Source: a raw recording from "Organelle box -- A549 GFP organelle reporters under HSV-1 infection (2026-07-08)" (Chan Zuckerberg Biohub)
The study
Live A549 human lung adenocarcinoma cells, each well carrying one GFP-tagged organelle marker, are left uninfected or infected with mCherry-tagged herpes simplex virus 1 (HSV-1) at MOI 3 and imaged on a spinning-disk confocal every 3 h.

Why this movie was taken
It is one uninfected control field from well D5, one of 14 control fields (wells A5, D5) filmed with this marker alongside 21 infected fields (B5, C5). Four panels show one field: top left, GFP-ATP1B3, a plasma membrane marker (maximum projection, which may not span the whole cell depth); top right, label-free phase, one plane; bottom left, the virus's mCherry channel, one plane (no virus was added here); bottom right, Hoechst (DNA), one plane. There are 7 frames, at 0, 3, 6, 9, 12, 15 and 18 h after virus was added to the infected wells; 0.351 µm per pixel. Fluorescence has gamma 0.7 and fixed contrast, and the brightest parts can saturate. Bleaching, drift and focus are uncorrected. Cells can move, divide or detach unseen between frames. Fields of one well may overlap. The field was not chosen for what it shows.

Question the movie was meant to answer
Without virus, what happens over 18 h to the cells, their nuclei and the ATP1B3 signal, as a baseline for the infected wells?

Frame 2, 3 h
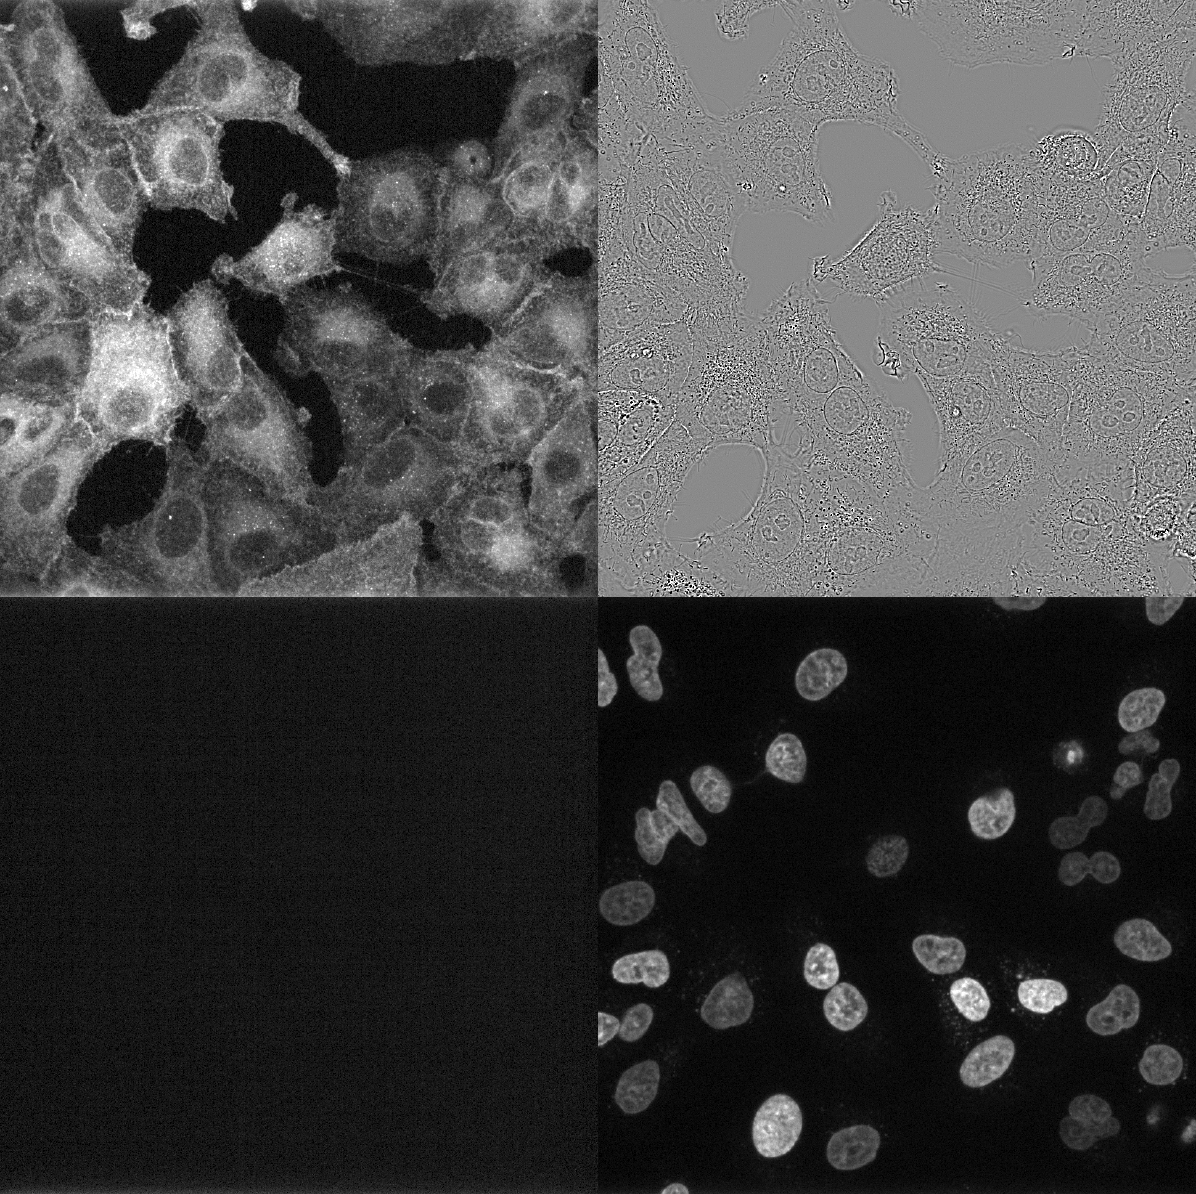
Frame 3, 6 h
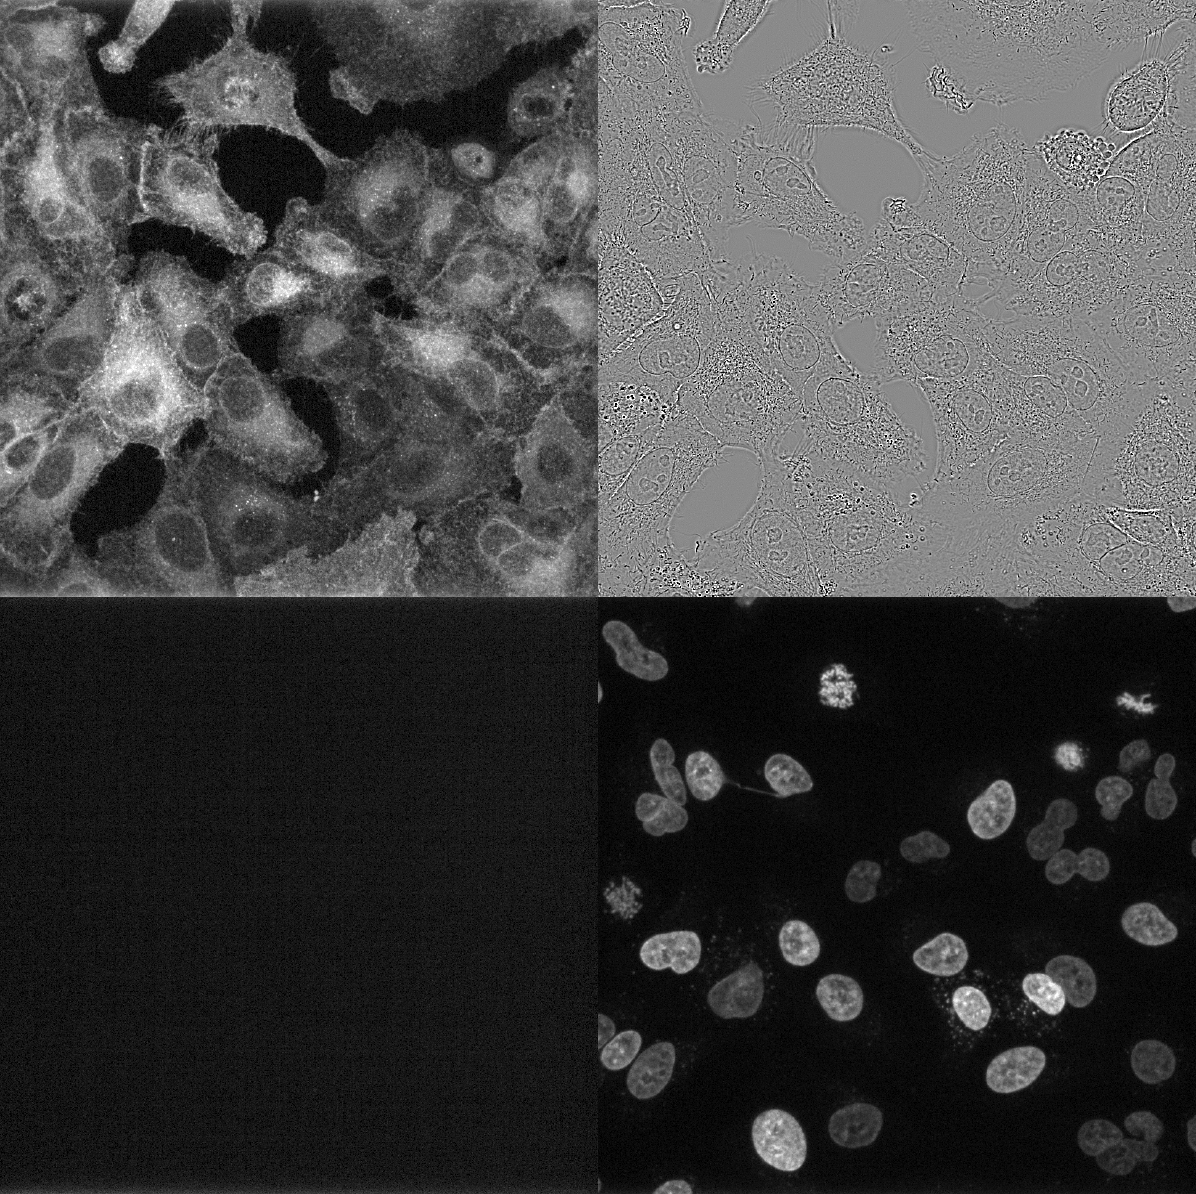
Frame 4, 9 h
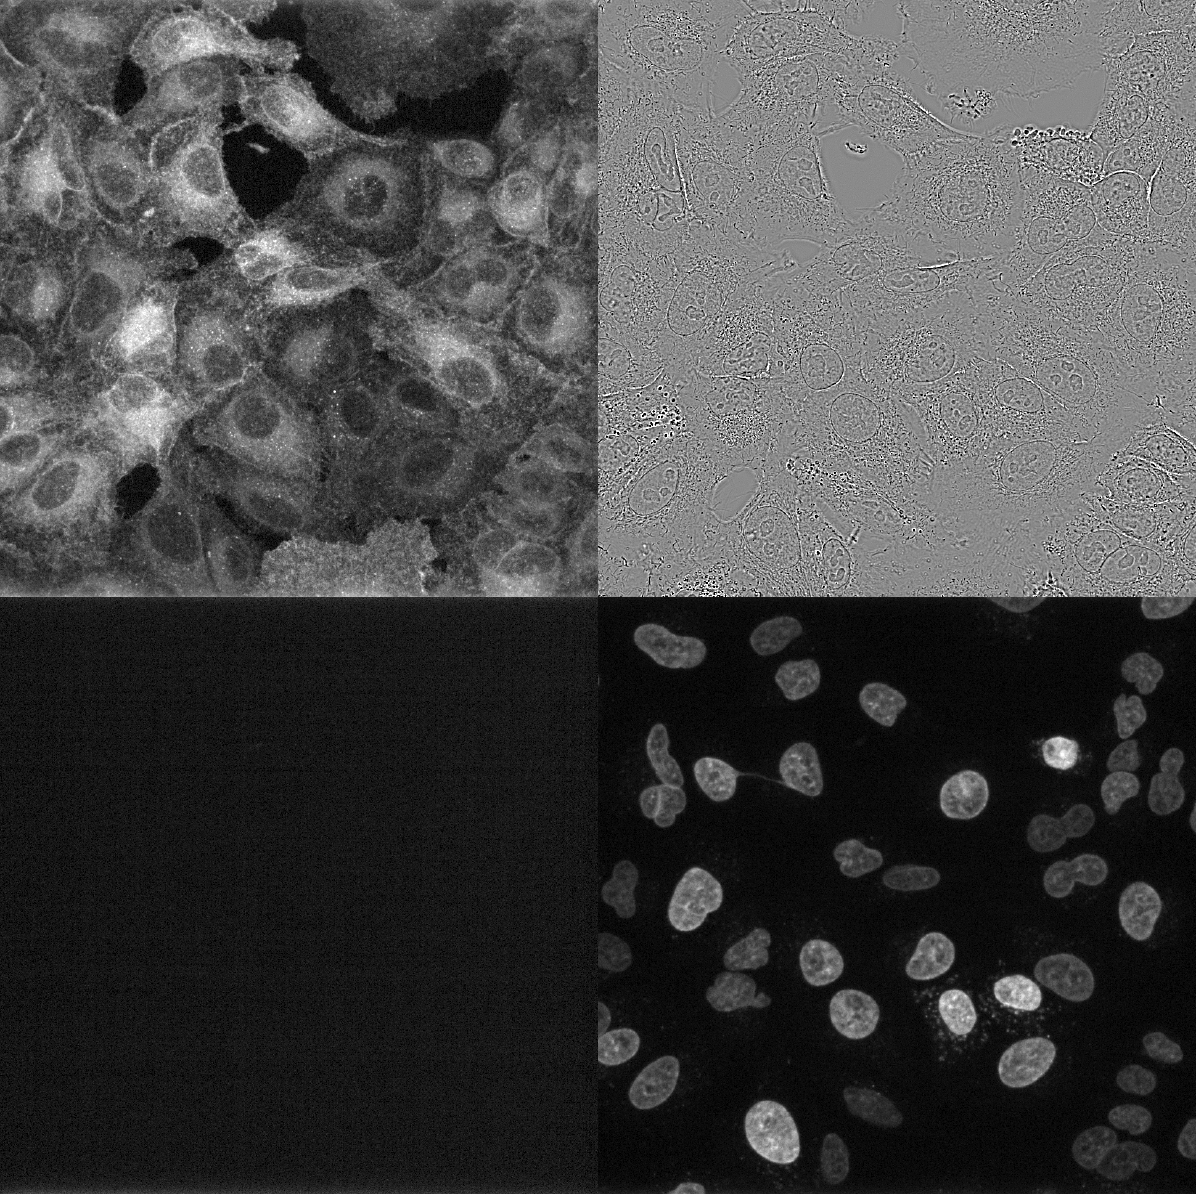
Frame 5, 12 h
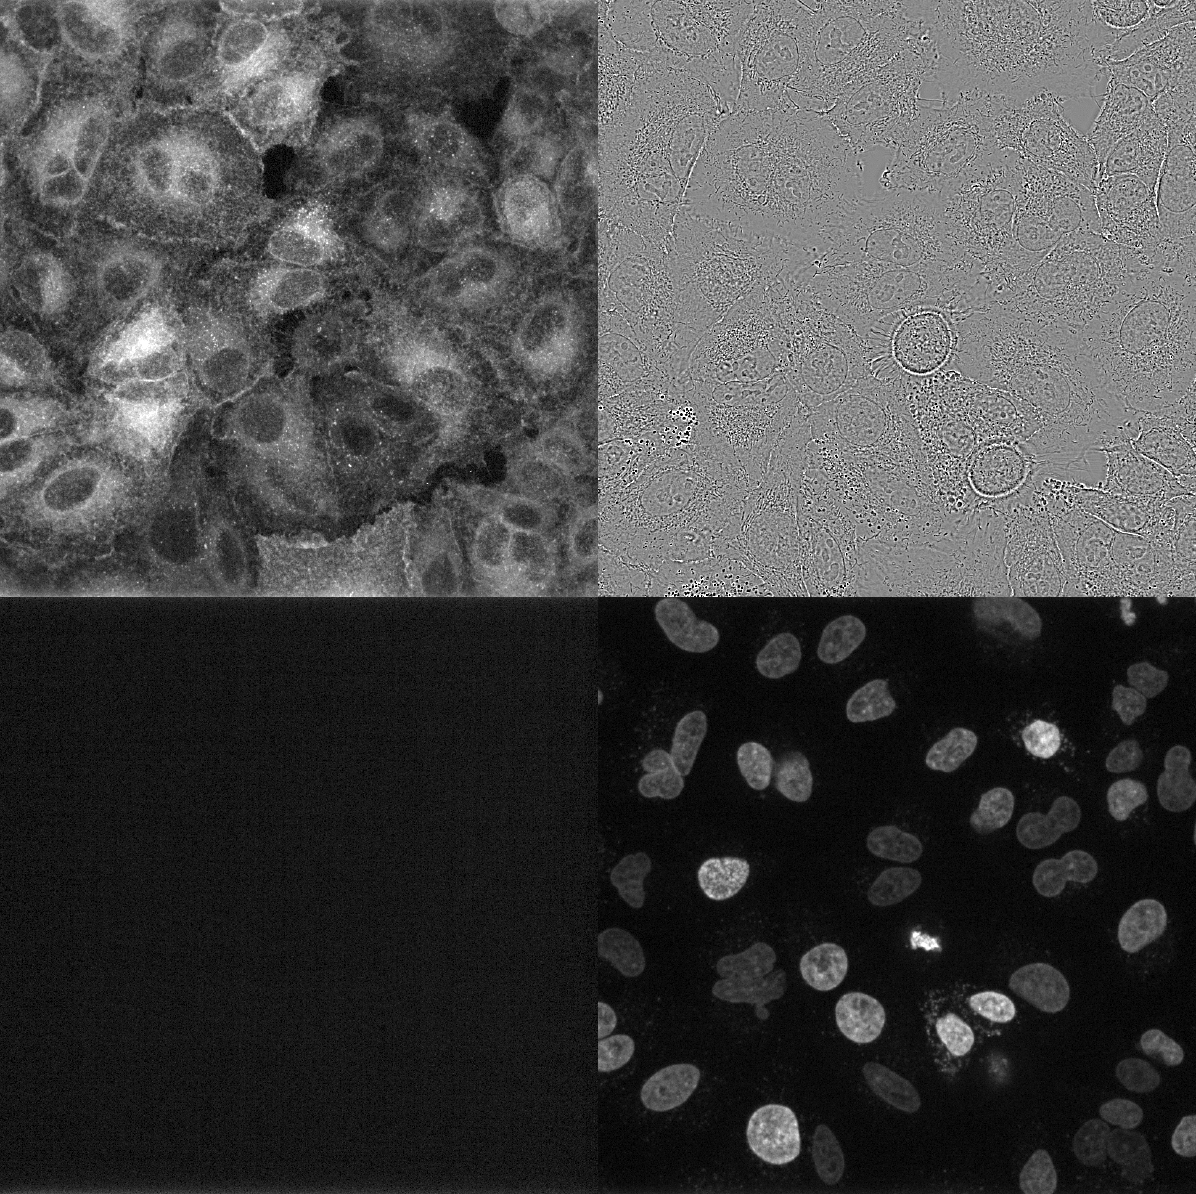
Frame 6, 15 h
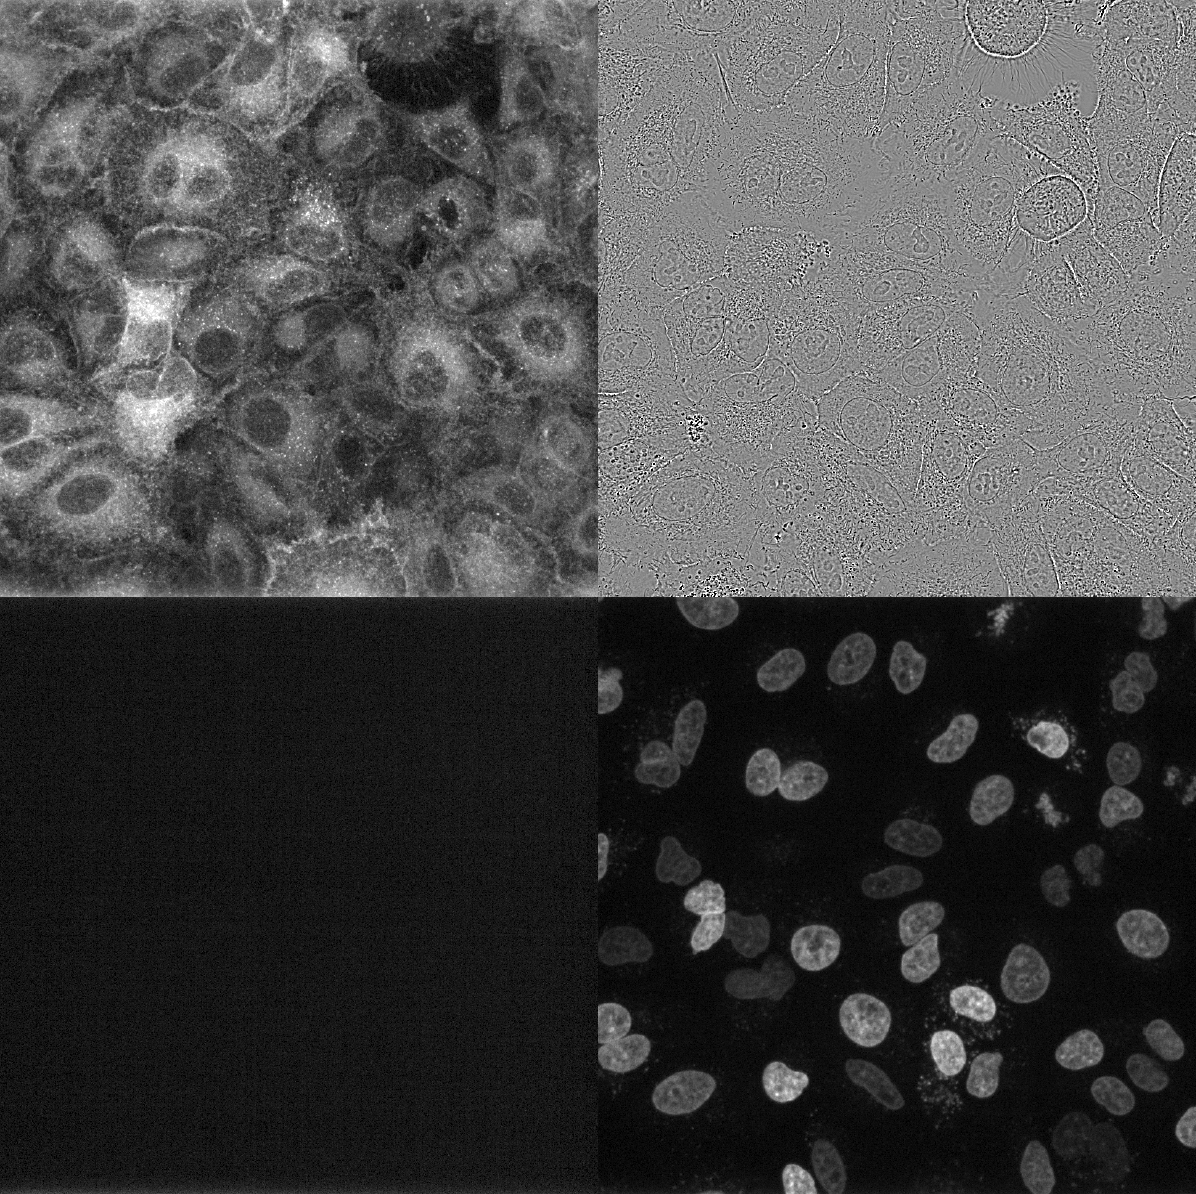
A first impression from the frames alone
A long-lived chromatin bridge is followed by an apparent binucleate cell. Seen: a thin Hoechst thread joins two separated nuclei at 3, 6 and 9 h and crosses an ATP1B3 border at 6 h. At 12 and 15 h the thread is gone and both nuclei sit inside one large ATP1B3 outline. At 18 h the space between them is filled with bright ATP1B3 and no border is visible. Known: unresolved bridges can delay abscission and lead to furrow regression. Inference: the daughters remerged at least 6 h after division, which is late. This would be a spontaneous route to tetraploidy without virus, and it could be mistaken for virus-induced fusion in infected wells.

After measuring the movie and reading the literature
Sister cells tied by DNA apparently merge back
In one uninfected field, two lung cancer cells joined by a thin strand of DNA had a membrane between them for at least three hours, then the membrane faded and both nuclei appeared to share one large cell.

When a cell divides, a strand of DNA can stay stretched between the daughters. The final cut is delayed, and the daughters may collapse back into one cell with two nuclei. One pair in this uninfected field appears to do this: 1 pair, in 1 of 6 movies examined. No other movie showed the full sequence.

First, the limits. Without a z-stack, a remaining membrane cannot be excluded. The division came before the movie, so sisterhood is inferred. And fading of a border is common here: of 17 other strong-border entries followed for 6 h in four control fields, 11 also fell below the same score. Loss of the border signal therefore cannot carry the claim alone.

At 0 h two nuclei touch. By 3 h they are apart, joined by a Hoechst thread that persists at 6 and 9 h. Its mean is 28 to 41 grey levels against 12, while an unbridged pair shows only background. At 3 and 6 h the border between them is the strongest of the frame's measured pairs, and the thread crosses it. At 9 h the border persists above but is weak where the thread runs. At 12 and 15 h both nuclei lie in the middle of one large outline with one halo of GFP. GFP over the two nuclei, unequal at 3 to 9 h (log2 0.52 to 0.75), evens out to 0.10 to 0.19. Two close pairs elsewhere that lost border score instead kept unequal GFP. Against this, the outer rings are unequal again at 18 h, and one separate pair also evened out.

Could processing create it? The GFP is a maximum projection, which could hide an edge between crowded or overlapping cells; that is the main rival (about 15%). Hoechst is a single plane, so the thread may leave focus at 12 h rather than break. Gamma and fixed contrast would not create a line that ends on two moving nuclei. Three-hour gaps leave the nuclear identity inferred, though linking supports it.

Late cytokinesis failure is best supported (about 78%). That the thread caused it, and that the result is tetraploid, is untested.

The record has no paper. The nearest opened work, in mammary cells, saw binucleation 4.6 to 12.0 h after anaphase in 3 of 14 treated cells (PMC3343085). Late merger is therefore known. What is left is one example in untreated A549 cells, a reminder that one binucleate cell in an infected well need not be viral fusion.

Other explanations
1. Two close or overlapping cells whose border became invisible in the projection: about 15%. For: 11 of 17 other strong-border entries also fell below 13 within 6 h, two of them close pairs that still look like separate cells; borders in the field weaken with crowding; no z-stack; ring GFP is unequal again at 18 h. Against: single outline with both nuclei central, one halo, GFP over the nuclei evening out, and this cell's outer rim still visible at 12-15 h.
2. Wrong identity at 12 h: about 4%. Against: a check linking, areas and brightness. For: 3 h gap and a 14 µm move.
3. Fusion of two fully separated cells: about 2%. Against: the DNA thread and no virus. Not separable from furrow regression at 3 h spacing.
4. Thread not DNA: about 1%. Against: it meets both nuclei in three frames while they move.
On cause only: Hoechst plus light could promote bridges (a related dye does, PMC10509460), but this one was present by 3 h; untested.

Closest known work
PMC3343085 (opened): nearest. Human mammary epithelial cells; of 14 bleomycin-treated cells filmed for 22 h, 3 became binucleate by furrow regression 4.6 to 12.0 h after anaphase onset, 5 broke the bridge, 4 kept a string, with strings still seen at 21.3 h. Same: bridge, long delay, late regression, binucleate. Differs: H2B-GFP and induced damage there; untreated A549 with a membrane marker here. Left as new: one example in this cell line, and one frame suggesting that the border faded first at the thread.
PMC12217976 (passages): binucleation by furrow regression as an outcome of unresolved bridges.
PMC8699595 (passages): review stating the same; cites Steigemann 2009 (not opened).
PMC4718638 (passages): bridges rarely break in anaphase; furrow regression as one fate.
PMC10509460 (passages): SiR-Hoechst with light causes anaphase bridges; different dye.
PMC5192180 (search abstract only): checkpoint failure gives binucleate cells.

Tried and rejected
Ridge score as proof of border loss: rejected, since most other strong borders also lost score in 6 h, and nuclear rims and perinuclear GFP score as ridges. Outer-ring GFP equality as proof of shared cytoplasm: rejected as specific, because a separate pair also equalises and early rings include cell-free gaps. First version of the null test failed with a code error and was rerun. C5_6 automated path ran through another nucleus, redone in a check. D5_1 as a second full case: rejected, no measurable prior border. Phase panel not analysed. No rate estimated.

